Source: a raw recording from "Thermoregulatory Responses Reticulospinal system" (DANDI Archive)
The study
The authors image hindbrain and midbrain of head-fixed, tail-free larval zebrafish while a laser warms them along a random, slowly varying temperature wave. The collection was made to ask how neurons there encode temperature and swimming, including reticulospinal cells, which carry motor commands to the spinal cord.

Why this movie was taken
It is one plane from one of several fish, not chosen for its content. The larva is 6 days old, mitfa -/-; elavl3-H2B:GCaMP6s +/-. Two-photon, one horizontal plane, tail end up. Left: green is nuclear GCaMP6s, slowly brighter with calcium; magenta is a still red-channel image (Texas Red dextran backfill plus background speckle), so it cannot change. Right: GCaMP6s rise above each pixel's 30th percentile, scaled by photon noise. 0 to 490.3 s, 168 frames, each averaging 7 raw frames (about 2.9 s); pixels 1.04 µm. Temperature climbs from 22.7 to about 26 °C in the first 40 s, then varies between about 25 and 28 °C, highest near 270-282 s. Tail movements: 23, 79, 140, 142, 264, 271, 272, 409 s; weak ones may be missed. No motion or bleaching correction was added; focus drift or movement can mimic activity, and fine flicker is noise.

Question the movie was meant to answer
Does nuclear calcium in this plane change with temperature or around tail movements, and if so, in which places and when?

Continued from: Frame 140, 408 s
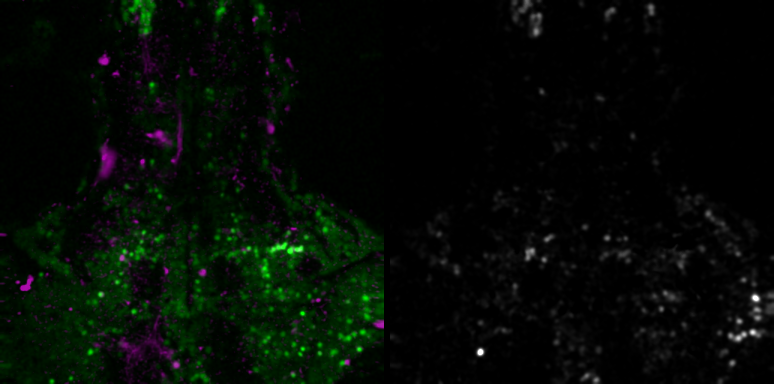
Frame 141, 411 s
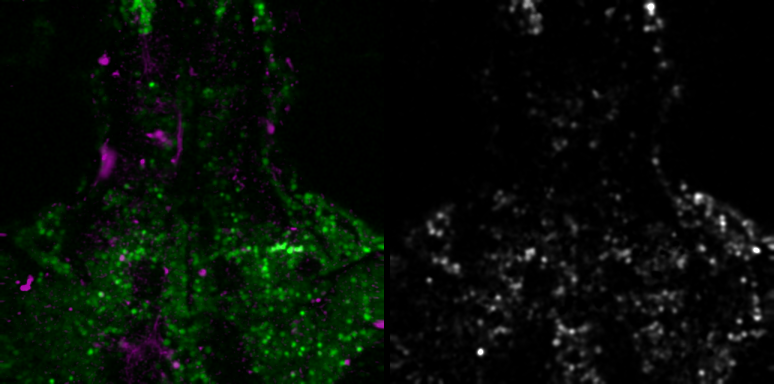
The tail movement at 409 s recruits the swim-linked population again. Both lateral hindbrain lobes gain nuclear calcium, by about the same fraction of their baseline, and on the edge-file side the file itself and the lateral caudal file light up. The compact group opposite and a rostral midline group join, the middle hindbrain responds weakly, and one caudal group brightens while its partner does not. The modest lobe signal at 408 s has become a full burst, so this looks like the same recruitment as at 79, 140 and 271-272 s, from motor-command copies or sensory feedback.

The rostrolateral midbrain assembly does the opposite: its marginal nuclei mostly dim in place, the brightest falling most, as its earlier event decays. Their fixed positions argue against sideways displacement there, and the swim does not re-ignite them. The intense midbrain nucleus opposite also persists nearly unchanged. However, hooked and streaked signal along the lobe rim is not nucleus-shaped, so local tissue movement probably exaggerates the rise there.

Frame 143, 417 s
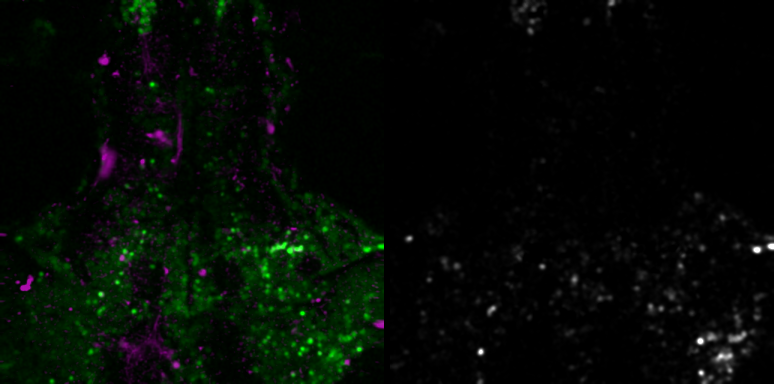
The swim-linked population loses its drive while a local midbrain group switches on. Both lateral hindbrain lobes, the edge file, the lateral caudal file and the middle hindbrain lose most of their nuclear calcium signal by 414 s and are nearly dark by 417 s, about 8 s after the movement. The decay fits a brief motor or sensory drive, but nuclei in the opposite lobe also drop out of raw fluorescence, so a depth change may steepen it.

On the edge-file side, a compact set of rostrolateral midbrain nuclei ignites by 414 s and is brighter at 417 s, while the marginal nuclei lateral to it dim. Recurrent excitation within part of the probable tectal assembly could explain this. My statement that the swim did not re-ignite the assembly was premature: delayed triggering is possible, as is coincidence.

The far-lateral site, dark at 408 s, had already brightened with the burst at 411 s; it becomes an intense pair beside the cleft at 414 s and remains bright at 417 s. As after the 79 and 140-142 s movements, it rises with the swim and outlasts the lobes, though displaced tissue could produce this. The intense midbrain nucleus opposite persists, independent of the swim-linked decay.

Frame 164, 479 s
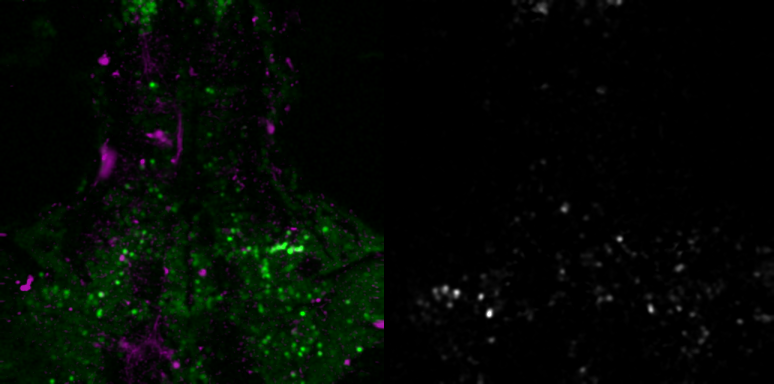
A new group of neurons activates on the side opposite the edge file after a long lull, with no movement detected since 409 s. First the earlier midbrain activity runs its course: the compact group on the edge-file side keeps growing to a peak at 420 s, then fades to weak nuclei by 429 s, and the intense nucleus opposite is dark by then. The far-lateral pair is nearly gone by 437 s. The caudal groups rise weakly and the transverse band clearly at 440-443 s, as the fish warms from about 26.4 to 27 °C, again without a swim and with the lobes low. A long cooling follows, and the plane is almost silent at 470 s except for nuclei that lit in earlier coolings, such as the caudal cell.

By 479 s, near the end of this cooling, a row of rostrolateral nuclei opposite the edge file brightens, with a few strong cells medial to it, while the lateral hindbrain lobes stay weak. The row resembles the strings seen there at 147 and 182 s, so local recurrent recruitment is plausible; a thermal trigger or depth shift also remains possible, since scattered nuclei and smeared caudal groups brighten too. At least one medial cell is among those that lit in earlier coolings.

One neuron near the medial end of the transverse row fires earlier, by 470 s, and holds its place, so its activity is more secure.

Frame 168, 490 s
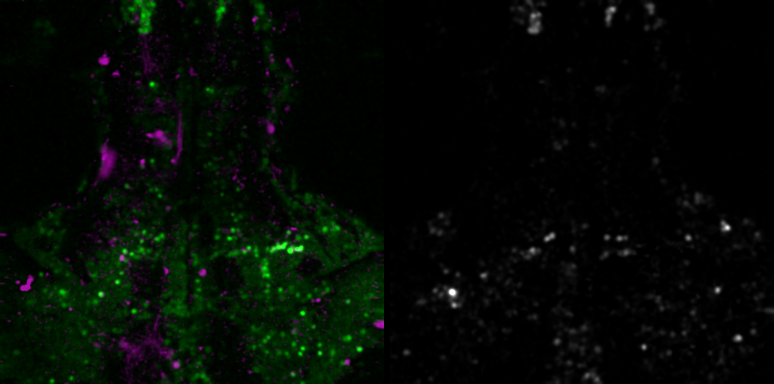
A small rostrolateral assembly opposite the edge file goes through a local burst, again with no movement detected since 409 s. Its few nuclei, moderately bright at 479 s, become intense by 481 s. The lateral members fade by 487 s, leaving mainly one medial neuron bright at 490 s. The nuclei hold their places while the strong cells medial to them dim, so the depth shift I allowed at 479 s is a poor explanation for this group. Recurrent excitation followed by unequal firing or calcium clearance is probable. On the edge-file side, one lateral nucleus peaks at 481-484 s and then fades.

A wider pattern follows as the fish warms again, from 25.1 to 25.9 °C: parts of the transverse band brighten on both sides at 487 s, and by 490 s the caudal groups join. The same cells rose with the warmings at 123-132, 214 and 440-443 s, so rising temperature is the likeliest drive. Both lateral lobes and the edge file also rise faintly, so a weak missed movement could be added, although no abrupt tissue shift marks one. Raw fluorescence changes in the caudal groups and around the transverse row, so temperature-linked depth drift may contribute, and the recording ends before decay could test this.

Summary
Most neurons here carry nuclear GCaMP6s, so brightness reports firing smoothed over seconds. Three patterns alternate with near silence.

A swim-linked population, comprising the lateral rostral hindbrain lobes, edge file, lateral caudal file, a compact group opposite and midline cells, brightened around movements at 23, 79, 140-142, 271-272 and 409 s and usually faded within about 10 s, consistent with brief motor-command copies or sensory feedback. The lobes may be lateral cerebellum. A similar event at 291 s came with an abrupt tissue lurch like those at detected movements, so it was probably a missed swim.

Two caudal groups and a transverse band rose with warming, often without a swim: during the first warming, then at 123-132, 170, 214, 258-276, 388-408, 440-443 and 487-490 s. They fell when temperature fell. Separate nuclei, including a rostral row and a caudal cell, did the reverse, lighting during cooling.

Compact rostrolateral midbrain assemblies, probably tectal, fired mostly apart from swimming: on the edge-file side at 41-44, 241-250, 346-358, 390-408 and 414-426 s, and opposite at 479-490 s. Individual neurons also fired alone, including one in the middle hindbrain peaking at 382-388 s.

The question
Yes for both, with a caveat for temperature. Calcium changes around tail movements, most convincingly in both lateral lobes, the edge file and the lateral caudal file, where movement times explain 62-74% of the variance after 50 s that temperature change does not, and temperature change adds at most 5%. Tissue displacement coincides with movement, so amplitudes are uncertain, and motor and sensory drive cannot be separated.

Calcium also follows temperature change. Away from movements, one caudal group and the transverse band track the rate of warming with a lag of about 3-6 s (correlations about 0.8 and 0.75, never reached when the temperature trace was shifted in time). They follow rising temperature rather than its level: the band fell at 279 s while the fish was still near 28 °C. The other caudal group does so more weakly. The caveat is that the tissue itself shifts slightly with temperature. The cooling-linked nuclei change almost without lag and sit among warming-linked ones, so some may only move in and out of focus. The lag and clustering of the warming-linked groups favour real firing but do not prove it. One other fish had temperature-linked nuclei, mostly of the cooling kind and without lag; a second had essentially none.

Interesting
1. Warming-rate signals in caudal groups and transverse band. Adapting heat input could drive these cells and help time swims; two of the steeper warmings were followed by movements at 140 and 264 s. Confidence is moderate for the response, low for a role in swimming. Depth-corrected volumetric imaging with a calcium-independent nuclear marker, and repeated identical heat ramps, would test it.

2. Rostrolateral assemblies ignite repeatedly, in warming and in cooling. At 346-361 s activity began caudally and filled the rostral part while the lobes stayed quiet. Recurrent excitation could recruit neighbours. I am fairly confident the activity is local, less so of its tectal identity or spontaneity. Spontaneous recurring assemblies are known in the larval tectum (PMC8075578). Anatomical registration, faster imaging in darkness, and local silencing would test this.

3. Lobe balance varied. Relative to baseline, the edge-file side led at 26 s and slightly at 273 s, the lobes were near equal at 82 and 411 s, and the opposite lobe, with its compact group, led at 141 and 291 s. Turn direction or swim strength could set this. Confidence is low, because plane tilt and displacement could mimic it. Motion-corrected imaging across many left and right turns would test it.

